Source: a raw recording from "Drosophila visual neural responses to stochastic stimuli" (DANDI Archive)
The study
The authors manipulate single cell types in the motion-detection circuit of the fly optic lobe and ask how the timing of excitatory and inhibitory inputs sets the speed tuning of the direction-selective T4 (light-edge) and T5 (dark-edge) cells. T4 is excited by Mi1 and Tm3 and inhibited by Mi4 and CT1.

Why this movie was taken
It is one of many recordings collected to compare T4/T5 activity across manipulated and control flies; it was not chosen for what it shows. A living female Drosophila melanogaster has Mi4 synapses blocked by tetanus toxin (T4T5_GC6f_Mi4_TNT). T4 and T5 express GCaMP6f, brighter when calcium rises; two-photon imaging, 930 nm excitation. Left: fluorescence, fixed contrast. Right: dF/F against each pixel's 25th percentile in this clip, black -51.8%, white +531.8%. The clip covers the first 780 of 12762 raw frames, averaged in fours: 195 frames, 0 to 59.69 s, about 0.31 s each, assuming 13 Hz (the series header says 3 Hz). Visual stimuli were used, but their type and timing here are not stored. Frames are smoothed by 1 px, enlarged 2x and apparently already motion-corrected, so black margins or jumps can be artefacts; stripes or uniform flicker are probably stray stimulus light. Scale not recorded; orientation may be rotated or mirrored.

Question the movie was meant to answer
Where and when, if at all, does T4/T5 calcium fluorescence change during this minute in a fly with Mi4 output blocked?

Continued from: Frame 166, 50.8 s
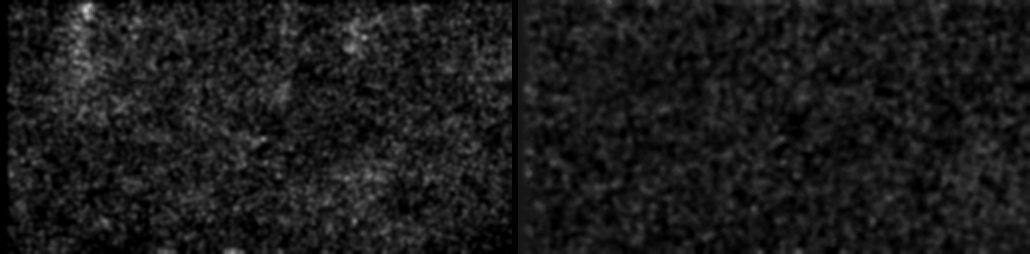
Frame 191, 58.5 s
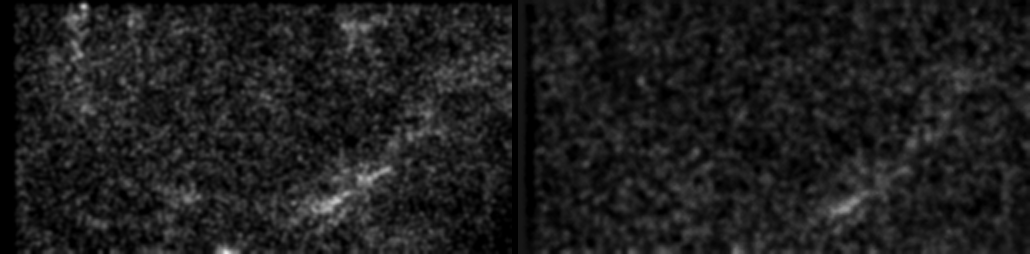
The T4 and/or T5 neurites rest for about eight seconds, then a long oblique band of them rises together. The band appears faintly by 56.9 to 57.2 s, and by 58.5 s it is brighter in fluorescence and modestly raised in dF/F, most strongly in a thin process near one end, with weaker fragments trailing toward the opposite edge. The rest of the neuropil, including the small branched patch, stays near baseline.

The same band, in the same place, rose from 8.3 to 10.5 s, just before the first sweep, so the stimulus sequence may be starting again. The even background is also beginning to climb, as it did then, which fits a screen getting brighter and weakens a spontaneous origin. The band mostly holds its line while brightening, so it could be one direction-tuned layer or a bundle of neurites driven together; no clear advance is visible. The compact edge spot stays in place, but the margin shifts near 58.5 s and a faint glow already lay here, so better focus may add to the rise. The near-silent rest persists without Mi4 release.

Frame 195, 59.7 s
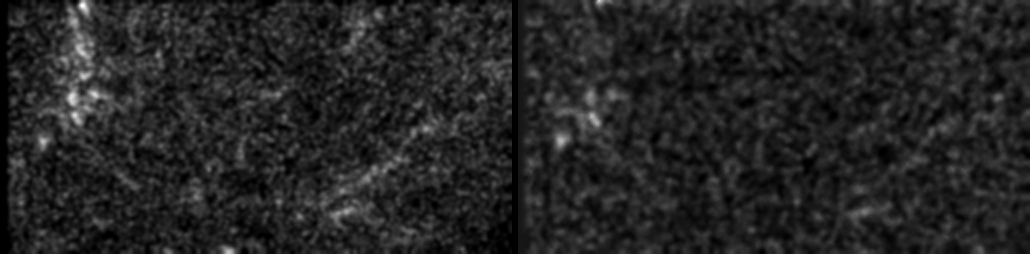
A separate group of T4 and/or T5 neurites probably becomes active as the clip ends, while the oblique band loses part of its calcium signal. Between 59.4 and 59.7 s, several bouton-like swellings on the opposite side of the neuropil brighten in both fluorescence and dF/F. The process leading from them to the field's edge sharpens mainly in fluorescence, as expected from a high baseline or better focus. This is the column of neurites where the first sweep began, and it brightened then in the same order, just after the oblique band. It has peaked about every 12 s, at 11.4, 23.7, 35.7 and 47.4 s, so this is probably the start of a new sweep, and the rising background suggests a light edge. It appears in only one frame, and the compact edge spot dims and returns meanwhile, so depth movement may contribute.

The band's thin line remains in fluorescence with little dF/F, so part of the 58.5 s brightening was probably baseline and focus; only a short process at its near end stays modestly raised.

Over this minute, T4/T5 activity without Mi4 release is sparse, brief and recurrent, but any effect of that loss needs matched controls and stimulus timing.

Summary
T4 and T5 compute the direction of moving light and dark edges and send axons to four direction-tuned lobula plate layers. T4 normally sets fast Mi1 and Tm3 excitation against Mi4 and CT1 inhibition; here Mi4 release is blocked, which removes one inhibitory input to T4.

The labelled neurites rest near baseline most of the time. Four sweeps of calcium cross the neuropil, each in about three to four seconds: 11.1 to 14.8 s and 23.4 to 26.2 s in one direction, then 32.6 to 35.7 s and 44.6 to 47.7 s in the opposite direction. An oblique band brightens before the first sweep (8.3 to 10.5 s) and again near the end (from about 57 s), followed at 59.7 s by the neurites where the first sweep began, so the sequence is probably restarting. A spatially even background rises with sweeps one and three and falls with two and four. It is probably stray light from the screen, so the stimuli were likely a light and a dark edge in one direction, then both in reverse. Four other flies of the dataset, including one labelled as a control, are active at similar times, which makes spontaneous waves unlikely.

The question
The movie answers this largely. Calcium fluorescence rises in local, successive groups of neurites during four sweeps and a probable fifth, and falls back between them. The clearest evidence is the swelling chain at 12.9 s, the advancing band and branched patch at 24.9 s, the group of swellings at 34.5 s and the corner-to-column sequence from 44.9 to 47.4 s, raised in both fluorescence and dF/F. The 59.7 s cluster appears in one frame.

The movie cannot assign single neurites to T4 or T5, confirm the stimulus, or show how losing Mi4 changes response size, duration or speed tuning. Those need stored stimulus timing, focus checks and matched control flies.

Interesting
1. The group of swellings that peaks at 34.5 s rises about five times more in that sweep than in the first, and hardly at all in the two probable dark-edge sweeps. That is what direction-selective T4 cells would do, so some direction preference seems to survive without Mi4 release. Fairly sure of the rises, less sure of the cell type, since focus may differ between sweeps; align to stimulus records and compare with controls.

2. The branched patch is bright at rest yet responds in all four sweeps (peaks at 13.2, 24.9, 33.8 and 45.8 s), most in the third. It may hold T4 and T5 neurites of several preferences. Sure of the responses, unsure of the make-up; label single cells or one subtype, with a calcium-insensitive red marker to check focus.

3. After the first sweep, the corner where it ended stays raised by roughly 15 to 40% of its peak until about 22 s, far longer than GCaMP6f decay; other groups fall quickly. Lingering T4 excitation under steady light, background activity or a focal change could explain it. Sure of the slow tail, unsure of the cause, and it is not as clear after later sweeps; repeat light edges and image in volume. All times assume 13 Hz.

